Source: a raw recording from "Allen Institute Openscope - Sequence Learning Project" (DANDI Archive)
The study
Head-fixed mice passively watch three 2 s greyscale natural movie clips (A, B, C) while two-photon microscopy images four visual cortical areas at two depths each. Random-order sessions precede and follow training with repeated A-B-C. The study asks whether neurons come to predict a learned sequence, and whether any prediction is shared across areas.

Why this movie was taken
It is one of many recordings, not chosen for its content. Awake female mouse 686385 (161 days; Cux2-CreERT2;Camk2a-tTA;Ai93) expresses GCaMP6f in upper-layer excitatory neurons; it brightens when a cell fires. Area PM, 275 µm deep, 68 min into a training session, in the random-order block after 500 A-B-C repeats; one earlier training session. Left: fluorescence. Right: dF/F against each pixel's clip median, 0% black to +59% white; steady brightness is therefore removed. 142 frames, about 0.42 s apart, 0 to 59.26 s; 1.19 µm per pixel. Four raw frames averaged per frame, motion-corrected, smoothed; speckle is noise. Running speed 0 throughout. Onsets (s): C -1.2, 0.8, 6.8, 38.8, 40.8, 44.8, 50.8, 52.8, 56.8, 58.8; B 8.8, 12.8, 20.8, 22.8, 28.8, 32.8, 48.8, 54.8; A 10.8, 14.8, 18.8, 24.8, 36.8, 42.8; grey 2.8, 4.8, 16.8, 26.8, 30.8, 34.8, 46.8.

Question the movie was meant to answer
Which cells change in fluorescence, when, and does this relate to the clip or grey screen being shown?

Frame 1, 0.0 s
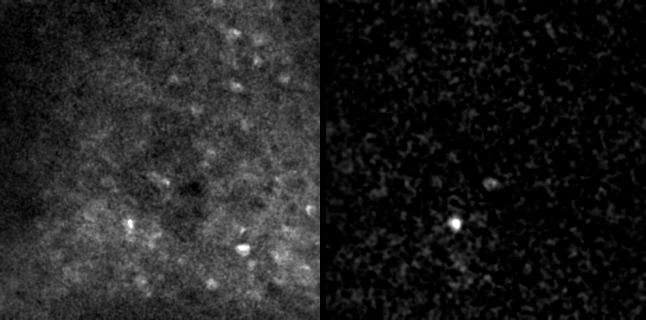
These are upper-layer excitatory neurons of PM, a higher visual area that receives strong input from primary visual cortex. At 275 µm they probably lie in deep layer 2/3, close to layer 4. When such a cell fires, calcium enters through voltage-gated channels and binds GCaMP6f, which brightens within tens to hundreds of milliseconds and fades over roughly a second or less as calcium is cleared. Each flash therefore reports recent spiking, and isolated single spikes may be missed. In other work, upper-layer cortex fires sparsely, with few cells active at once. The random-order block tests whether cells follow the clip itself, whatever came before it, after many A-B-C repeats.

Clip C has been playing for 1.2 s and the mouse is still. The population is mostly quiet: one neuron is strongly active, near the top of the dF/F scale, and a neighbour up and to its right is weakly raised, its signal faintly ring-like, as expected when GCaMP is kept out of the nucleus. The brightest soma in the fluorescence view, lower in the field, shows no dF/F rise, so its brightness is steady, perhaps from high indicator expression or resting calcium. One frame cannot tell whether clip C drives the active pair; later C presentations can test that.

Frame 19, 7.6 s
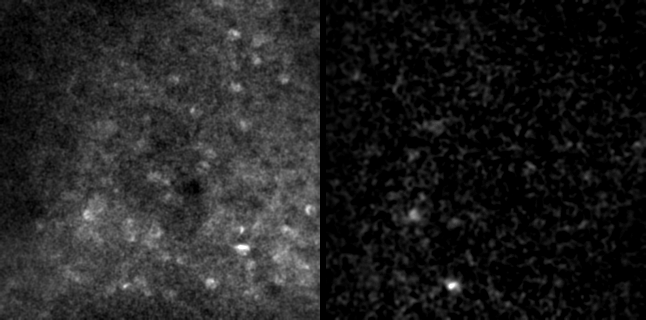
PM activity passes among small, changing groups of neurons, as expected of sparse upper-layer firing. The strong neuron from 0.0 s is back near baseline by 1.3 s, consistent with a brief burst and calcium clearance. By then, half a second into the next C, other cells fire: an elongated site that may be two touching somata, one farther to the side, and a third near the lower edge. Late in that C, only another lower cell is clearly raised.

Grey does not silence the area. A cell at the field edge climbs to saturation by 4.2 s, 1.4 s into the first grey, and fades by 5.0 s. In the second grey a few cells are raised from 5.5 s, and at 6.7 s, 1.9 s in, a left-hand neuron saturates before fading 0.3 s into C. The screen does not change at these moments, so internal activity probably drives them. Now, 0.8 s into another C, a lower neuron fires strongly and one to the left moderately. The lower one lies about one soma width from the lower cell active at 1.3 s, so it is probably a neighbour.

The trio of 1.3 s does not return early in this C, and the strong cell of 0.0 s is barely above noise. C alone is therefore not shown to drive them, though skipped trials or responses locked to one movie moment remain possible.

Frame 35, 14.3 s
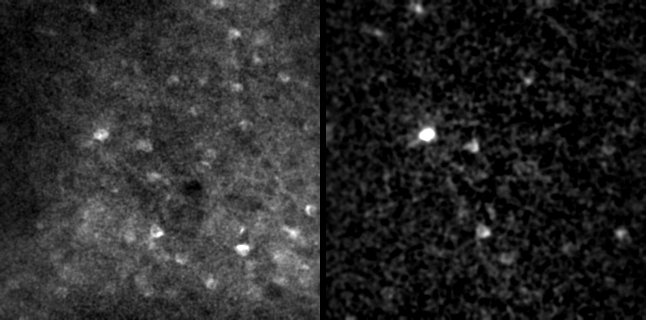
PM continues to signal through small sets of cells, but across this B-A-B stretch some return at the same moment of B. At 9.7 s, 0.9 s into B, a neuron beside the dark gap (probably a blood vessel) and another to its left fire strongly. From 10.1 to 10.5 s, 1.3 to 1.7 s in, a left-hand site, an upper-edge neuron and a lower neuron join while the neuropil brightens, probably from many axons and dendrites. Most have faded by 10.9 s, and A is much quieter.

Late in A, at 12.2 s, a small point on a thin neurite flashes, probably calcium entering a dendrite or axon crossing the plane. At 13.0 s, only 0.2 s into the second B, two touching lower somata are active; that is early enough that they may be carrying over from A.

The neuron beside the gap fires again 0.6 to 1.1 s into this B, as in the first. Now, 1.5 s in, the left-hand site saturates, with at least three others moderately active and the neuropil raised again. These repeats, after C and then after A, suggest that B's content drives some cells. The other neuron of 9.7 s does not fire this time, so responses vary from trial to trial.

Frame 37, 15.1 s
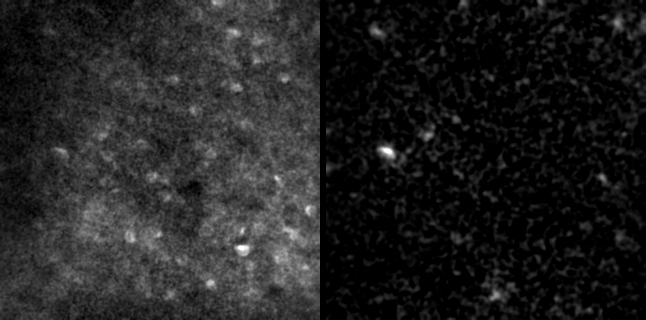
PM activity hands over from one small group to another across the B-to-A switch. The left-hand neuron that saturated the scale is still strong at 14.7 s and weak now, a fall over about 0.8 s that fits a burst ending and calcium being cleared. The moderately active cells have dropped close to baseline by 14.7 s and the neuropil signal has about halved, so the broad activity was brief and waned before B ended.

As that cell fades, a neighbour a few soma widths down and to its left lights up at 14.7 s and is still strong now, 0.3 s into A. Its rise came in the last moments of B, so A's onset probably did not start it, though A could be helping sustain it. Late B content, internal activity or an expectation learned from A-B-C training could each explain it, and one trial cannot separate them. The one-after-the-other timing does not show that the first cell drives the second.

A lower cell and an upper-left one are weakly raised early in A, too faintly to assign to the clip.

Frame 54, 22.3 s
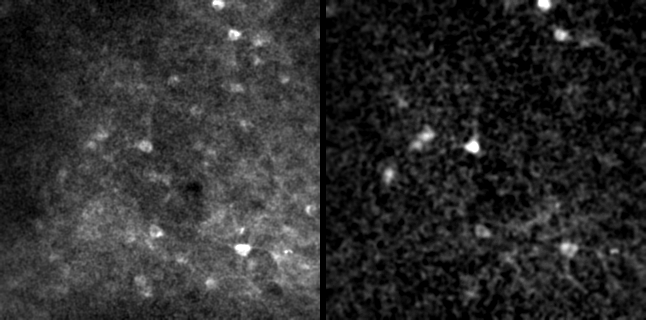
Late B again recruits many PM neurons together, giving the best evidence so far of responses tied to the clip. Now, 1.5 s into B, the left-hand neuron that saturated at the same moment of the previous B (14.3 s) is active again, with a touching neighbour. A central cell and cells near the upper edge also fire, and the neuropil brightens for the third B running, here by about 6%. The tissue pattern stays steady, so this is probably calcium in many axons and dendrites. The brightest soma, steady until now, rises with thin processes below it that look like its dendrites.

A second pattern sits at the end of A. After one upper cell fired at 16.4 s, one of the touching lower somata fired strongly at 16.8 s, just as A gave way to grey, its partner weakly. The rest of that grey and the first second of the next A held little activity. At 20.6 s, at the end of that A, the pair began to rise again, and both saturated at 21.0 s. All three As so far have ended this way, whether B or grey followed. B's onset is therefore not needed. Late A content could drive the pair, or A could trigger a learned expectation of B; these frames cannot separate the two.

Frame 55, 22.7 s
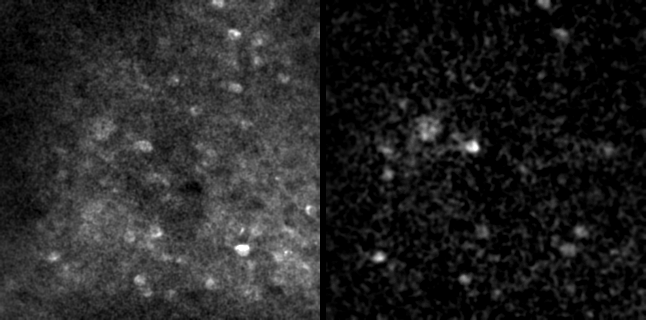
As B ends, PM's active group partly turns over, as it did 1.9 s into the previous B. The two cells near the upper edge dim within 0.4 s, consistent with a finished burst and calcium clearance, while the central neuron stays strong and may still be spiking. A lower-left neuron that was active 0.6 to 1.1 s into this B fires again, with weaker rises in a lower cell and one just above the brightest soma. These rises come before the next B begins at 22.8 s, so that onset cannot explain them; late B content or internal activity could.

The thin processes fade and the neuropil signal falls to about a third of its 22.3 s level, while the touching left-hand pair gives way to a patch wider than one soma. The surrounding tissue keeps its pattern, so a depth shift is not evident. The fall more likely means that the shared drive wanes before B ends, as in the previous B, and that thin axons and dendrites clear calcium quickly. The left-hand patch may be several neighbouring cells, or their processes, still active.

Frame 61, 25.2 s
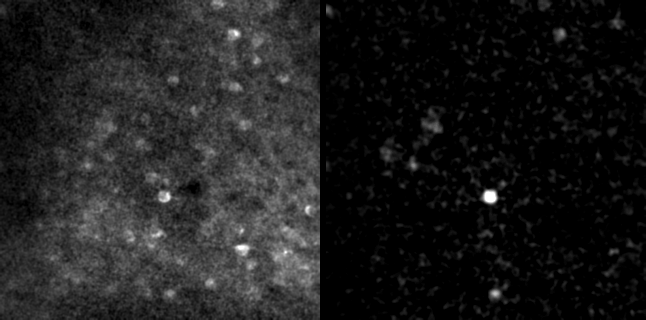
PM replays part of its late-B pattern in the second of two back-to-back Bs, strengthening the case that some cells follow the clip. From 1.2 to 1.6 s in, two left-hand somata light up strongly and merge into a broad raised patch, and the neuropil brightens again. An upper-edge neuron saturates at 1.2 s; at 1.6 s the central neuron and a second upper-edge cell fire, as they did 1.5 s into the previous B. Left-hand activity and raised neuropil have now marked this moment in all four Bs, preceded by C, A, A and B. The brightest soma stays flat this time, so it does not join every B.

Other cells differ in timing. The neuron beside the vessel-like gap fires at 0.7 s with thin processes, probably its dendrites; it also fired 0.4 to 1.1 s into the first two Bs. A lower cell, moderate at 14.3 s, climbs to saturation at 1.6 s. Early in this B, no touching lower pair fires strongly. That fits firing tied to the end of A, since no A came before.

Now, 0.4 s into A, the late-B group has faded and a ring-shaped neuron near the gap fires strongly, a single event not yet attributable to A.

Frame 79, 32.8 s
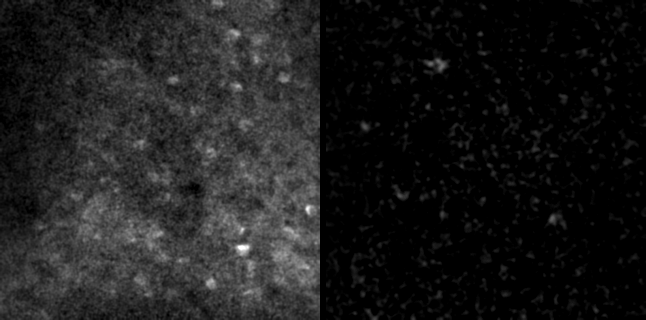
PM keeps firing sparsely through A and grey, then repeats part of its B pattern. The ring-shaped neuron near the gap is saturated in every frame from 0.4 to 1.7 s into A and back to baseline 0.9 s into grey. It probably kept spiking, since one brief transient should have faded.

An upper-right neuron that fired late in the last two Bs follows its own course. It saturates 0.8 s into A, is weaker late in A, saturates again from 0.5 to 1.4 s into grey, is moderate 0.2 s into B and is soon gone. Such firing across B, A and grey points to internal activity more than to one clip. As A ends, the touching lower pair fires again (26.9 s), with grey following, so the end of A has now brought it on four times out of four and B is not required.

In this B the neuron beside the gap saturates at 0.6 s with its processes lit, and at 1.5 s the lower neuron that fired 1.3 s into the first B fires strongly while the neuropil rises. The left-hand area is only faintly raised, so that site skips trials or depends on context; this B followed grey.

Now, at the next B's onset, faint activity is probably carryover from grey.

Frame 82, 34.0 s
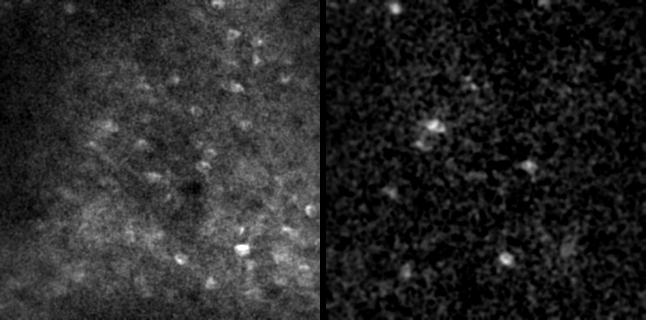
PM's left-hand cells become active again during B, so the late-B pattern regains support. One left-hand neuron rises by 0.8 s in and is still strong now, at 1.2 s, joined by a weaker neighbour just below it. They occupy the area active in earlier Bs, though I can't confirm every cell is the same. If they match, preceding grey does not explain the weak response in the last B, since this B also followed grey; skipped trials fit better.

Another neuron nearby saturates alone at 0.4 s, with a thin process below it, probably its dendrite, and is near baseline one frame later, which suggests a brief burst. The same site fired 0.2 s into the B at 20.8 s and weakly early in the two Bs since, so it may mark an early moment of B. No lower pair fires strongly early in B, again with no A before it. The neuron beside the gap, active in most earlier Bs, stays weak.

Now cells near the gap, low in the field and at the upper edge light up together and the neuropil is raised, as in every B so far. The low neuron fired at a similar moment of the Bs at 10.1 and 30.3 s. Mid-to-late B content recruiting several neurons explains this better than ongoing activity.

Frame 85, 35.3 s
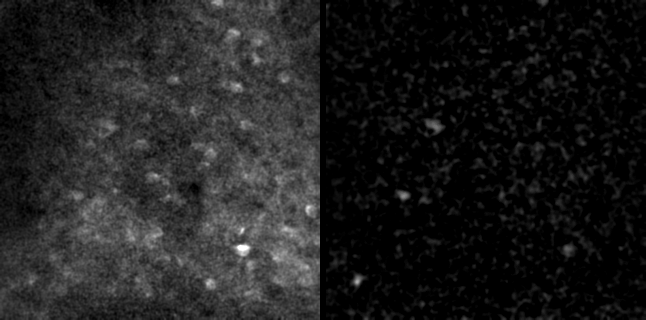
PM's active group turns over late in B, then most of it falls quiet within half a second of grey. At 34.5 s, 1.7 s into B, the left-hand site is still strong. Beside the gap, the cell active at 34.0 s dims while its touching upper neighbour fires; a cell just left of the gap and one at the upper edge also rise. The lower cell is back near baseline.

The brightest soma now rises to near saturation, stays high 0.1 s into grey as most others fade, and is faint at 35.3 s. That sustained rise and decay looks like spiking followed by calcium clearance. It came at nearly the same moment of B as at 22.3 s, though the soma skipped the B at 25.2 s, so late B may drive it on some trials.

The diffuse neuropil signal is about 4% up at 34.5 s, less than half that at 34.9 s and back to baseline at 35.3 s. It peaked late in B as before, so it follows the clip, and B's ending probably completes the fall. Two small lower-left sites become active in grey, probably from internal activity or B's offset.

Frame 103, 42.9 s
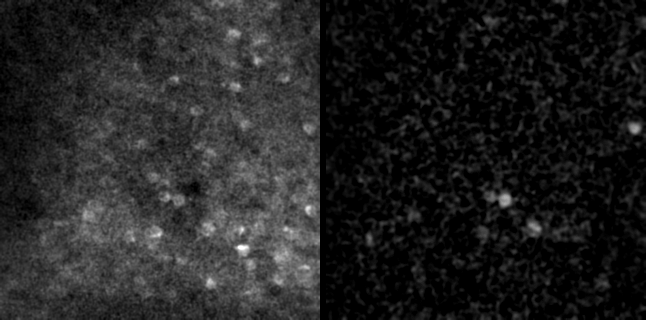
PM passes activity from a grey-period cell to a late-A cell and then to a new group in C. The left-hand neuron already raised at 35.3 s climbs late in grey and peaks at 37.0 s, 0.2 s into A. So late a rise makes B's offset alone an unlikely explanation, and internal activity more plausible; it was also weakly raised in the grey at 31.5 s. A is quiet at 1.0 s in, apart from a cell at the upper edge, but from 1.4 to 1.9 s the ring-shaped neuron near the gap saturates, as it did in the A at 25.2 s. That makes it an A candidate, though it missed the first three As.

At 39.1 s, 0.3 s into C, the touching lower pair fires once more after A, and two lower-left cells are active and peak at 39.5 to 39.9 s. At 39.9 s a right-hand cell saturates with a long dendrite, at the site of the 12.2 s flash.

In the second C, at 0.4 s, the elongated site, its companion and a lower cell are raised together, as 0.5 s into the C at 1.3 s. Here C came before, so early C content may drive this trio, and the lower cell does not always need A.

Now, 0.1 s into A, cells beside the gap, just below it and at the right edge are raised, probably from spiking late in C.

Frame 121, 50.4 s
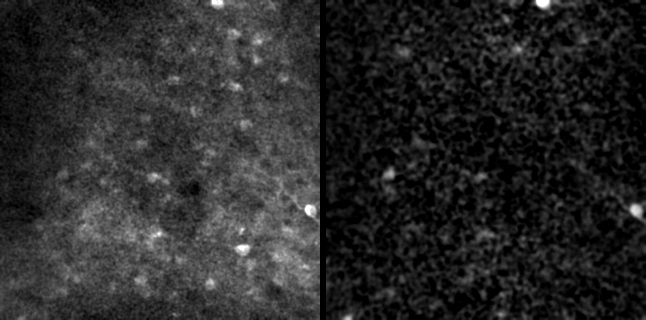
PM repeats its end-of-A firing and adds a B response at the usual moment. The ring-shaped neuron, the weaker of the two beside the gap at 42.9 s, saturates from 0.9 s into A until 0.2 s into C, a burst that C carryover cannot explain. It has now fired strongly in three successive As, after missing the first three. It is weak 0.6 s into C and moderate again late in C.

The touching lower pair fires strongly 0.2 to 0.6 s into C, again straight after A, making six As out of six. One of the two is almost dark by 46.7 s, then fires strongly alone from 47.5 to 47.9 s in grey, so it also fires without a clip, probably from internal activity. The left-hand neuron of 37.0 s then fires late in this grey too (48.3 s). Two touching sites above the brightest soma fire early in C with long, branching dendrites, probably because back-propagating spikes carried calcium into them; they are quiet by 46.7 s. An upper neuron saturates before A ends and stays high through most of C, suggesting repeated spiking that C did not start.

B is nearly quiet at 0.4 s, but at 0.8 s the neuron beside the gap saturates with its dendrites, as in most earlier Bs. Now, at 1.6 s, neuropil is raised and an upper-edge neuron, a right-edge neuron with a dendrite and, more weakly, a left-hand cell are active, supporting the late-B pattern.

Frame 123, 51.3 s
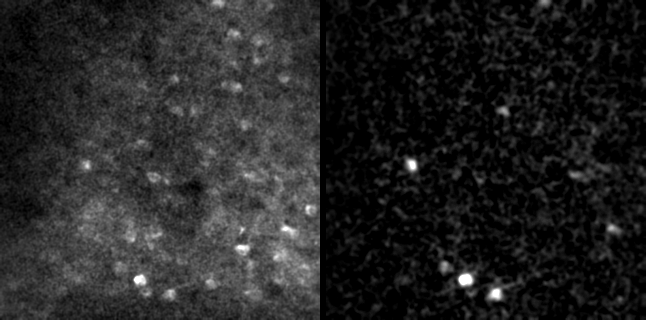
PM exchanges its late-B group for a new one across the B-to-C switch. The right-edge neuron is faint by 50.9 s and the upper-edge neuron stays strong until then, before fading, consistent with spiking ending and calcium clearing. The left-hand cell also fades, while a neighbour about two soma widths away fires and stays strong.

That neighbour and a lower neuron with a thin process, probably its dendrite, are already strong in the frame at 0.1 s into C. Each frame averages 0.42 s, so very early C could contribute, but both cells also rose at 24.8 s, as an earlier B gave way to A. Late B content is therefore the likelier drive. A second lower neuron instead jumps to saturation between 0.1 and 0.5 s into C, a better candidate for a C-onset response. It lies at the site of the upper member of the touching pair, whose partner stays weak here.

The elongated site and its companion rise weakly at the same moment. This group was also raised 0.4 to 0.5 s into the Cs at 1.3 and 41.2 s, and this C followed B. Early C can thus draw in these cells without A coming first, which is separate from the pair's firing at the end of A.

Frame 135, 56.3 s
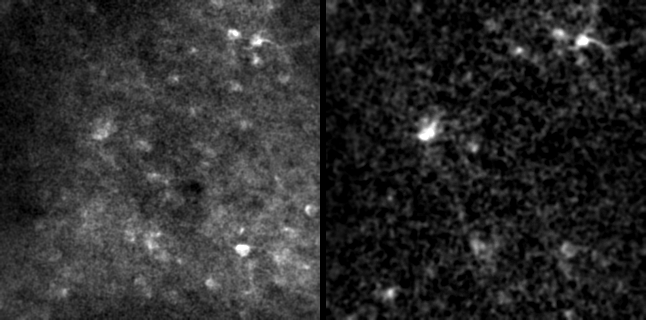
PM assembles its mid-to-late-B pattern again, strengthening the tie to the clip. Now, 1.5 s into a B that follows C, the left-hand site saturates as a blurred patch, two upper-edge neurons fire, one filling its dendrite with calcium, and a central cell is weakly raised. The brightest soma and its process rise slightly. Neuropil is diffusely raised by about 6%, as at this moment of all seven earlier Bs. I can't match every cell. With preceding clips or grey differing, visual content explains the recurrence better than a learned A-to-B expectation.

Earlier moments of B repeat too. At 0.3 s a neuron near the centre saturates at the site that fired 0.4 s into the B at 33.2 s. At 0.7 s the neuron just left of the gap fires moderately, as in most earlier Bs, though it was also raised 1.3 s into the first C, so it is not exclusive to B.

In the second C, at 0.6 s, the lower pair, the elongated site and its companion light up together and fade within about 0.4 s. That supports the early-C link, here after another C, with no A just before. One upper-left cell is raised at mid-C both times, a modest C candidate.

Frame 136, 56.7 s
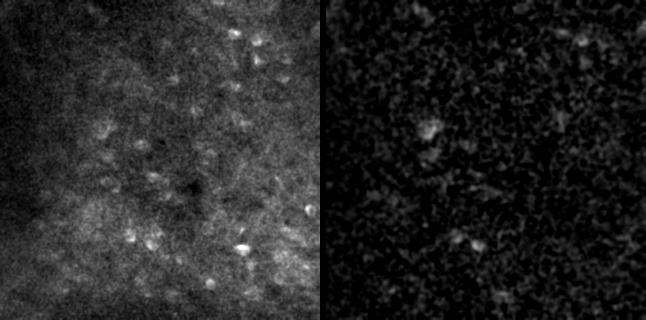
PM's late-B group winds down before B ends, with most of its cells dimming together within 0.4 s. Now, 1.9 s into B, the two upper-edge neurons are only faintly raised, and the dendrite of one has lost its signal altogether. That fits spiking having stopped, since a thin dendrite usually clears calcium faster than its soma. The left-hand site falls from saturation to moderate, and the central cell is near noise.

Two neighbouring lower-left somata now stand out, one newly raised and the other already weakly raised at 56.3 s. C starts only at 56.8 s, so it probably did not start them; late B content or internal activity could. Similar turnover came 1.9 s into earlier Bs, so different cells may follow successive movie moments, though I can't match these two to earlier cells.

The neuropil signal halves but stays above baseline, and the brightest soma dims with it. The same decline came before the end of earlier Bs, so it probably reflects weakening drive from the clip's last moments.

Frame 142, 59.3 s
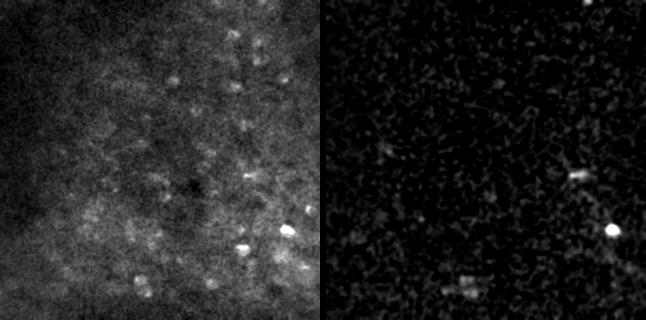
PM repeats an early-C pattern in two back-to-back Cs. Now, 0.5 s into the second C, a neuron above and to the right of the brightest soma saturates, with a faint process that is probably its dendrite, and an elongated site above it fires. Both were raised more weakly 0.4 s into the first C and faded within it. They were also active early in the Cs at 1.3, 41.2, 51.3 and 53.4 s, after both B and C, so neither needs one particular preceding clip. The saturating neuron has also fired in B, so it is not exclusive to C. A touching lower pair is moderately active now but was not in the first C, so its early-C link is real on many trials but not all.

Mid-C again raises an upper-left cell, with two upper neurons, before near silence at 1.6 s. The neuron left of the gap that fired in three As saturates in the frame at the second onset and is near baseline 0.4 s later. Visual delay makes C's onset an unlikely cause; late C or internal activity is likelier.

Overall, PM's firing is sparse and variable yet clearly related to the clips. Mid-to-late B raises neuropil and recruits cells every time, one pair fires at every end of A, and a small group often fires early in C. None of this establishes learned sequence prediction.

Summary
Upper-layer excitatory neurons of PM signal in brief bursts: spikes admit calcium, GCaMP6f brightens, and the signal usually fades within about a second. At any moment a few cells were active while most stayed near baseline, yet parts of the pattern recurred with the clips. Mid-to-late B was strongest: in all eight Bs the neuropil rose about 3 to 6% around 1.5 s in, and about eight sites were active per frame against one or two at that moment of A, C or grey. Single cells were less reliable: the neuron beside the gap fired 0.4 to 1.1 s into six of eight Bs, and left-hand cells fired later in six of eight. A touching lower pair fired at the end of all six As, whether B, grey or C followed, but at only one of 24 other switches. A small group fired about 0.5 s into many Cs. Grey-period firing (6.7, 37.0, 47.5 s) shows that cells also fire without a clip, probably through internal activity. The tissue pattern stayed steady, so depth shifts do not explain these events. In V1, neuropil responses are likewise more reliable than those of single cells (PMC5519560).

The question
Largely yes. Different small groups changed through clips and grey, and several changes relate to the clip. Late B is best supported, because it recurred after A, B, C and grey, so visual content explains it better than A-to-B expectation. The end of A is next: the pair lit within about 0.3 s of A's end every time. In the same field three days earlier, in fixed A-B-C order, it lit at eight of nine A-to-B switches and at no C-to-A switch. Either late A content or a learned expectation of B could drive it, since an expectation would appear whatever followed. The early-C group is reliable on most but not all trials. A ring-shaped neuron fired strongly in the last three of six As, and a left-hand neuron fired strongly in two of seven greys and weakly in others; both remain candidates. With six to ten presentations per clip and uneven predecessors, this minute cannot test learned prediction or sharing across areas.

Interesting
1. Different cells marked successive moments of B: a central site near 0.3 s, the neuron beside the gap near 0.8 s, left-hand, upper-edge and lower cells near 1.5 s, others as B ended. Cells may each prefer particular movie content, as V1 cells do in natural movies (PMC8397750). Fairly sure of the order. Test: compare peak times across many trials, and play B reversed or shuffled.

2. The lower pair fired at every end of A, even before grey. It may see late A content or carry a learned expectation of B. Sure of the timing, unsure of the cause. Test: compare the same cells before training, and train with a different order.

3. Single cells skipped presentations although neuropil responded every time and the mouse stayed still: left-hand firing was weak in the B before 32.8 s yet strong at 34.0 s, both after grey. Eye position, arousal or spike threshold could gate output. Fairly sure of variability, unsure of cause. Test: relate responses to pupil size and gaze.

4. Some somata fired with processes lit, probably dendrites (39.9, 45.4, 49.6 and 56.3 s). Back-propagating spikes or local dendritic events could carry this calcium. Confident about the processes, not the mechanism. Test: faster imaging across several depths, comparing dendritic and somatic onset.

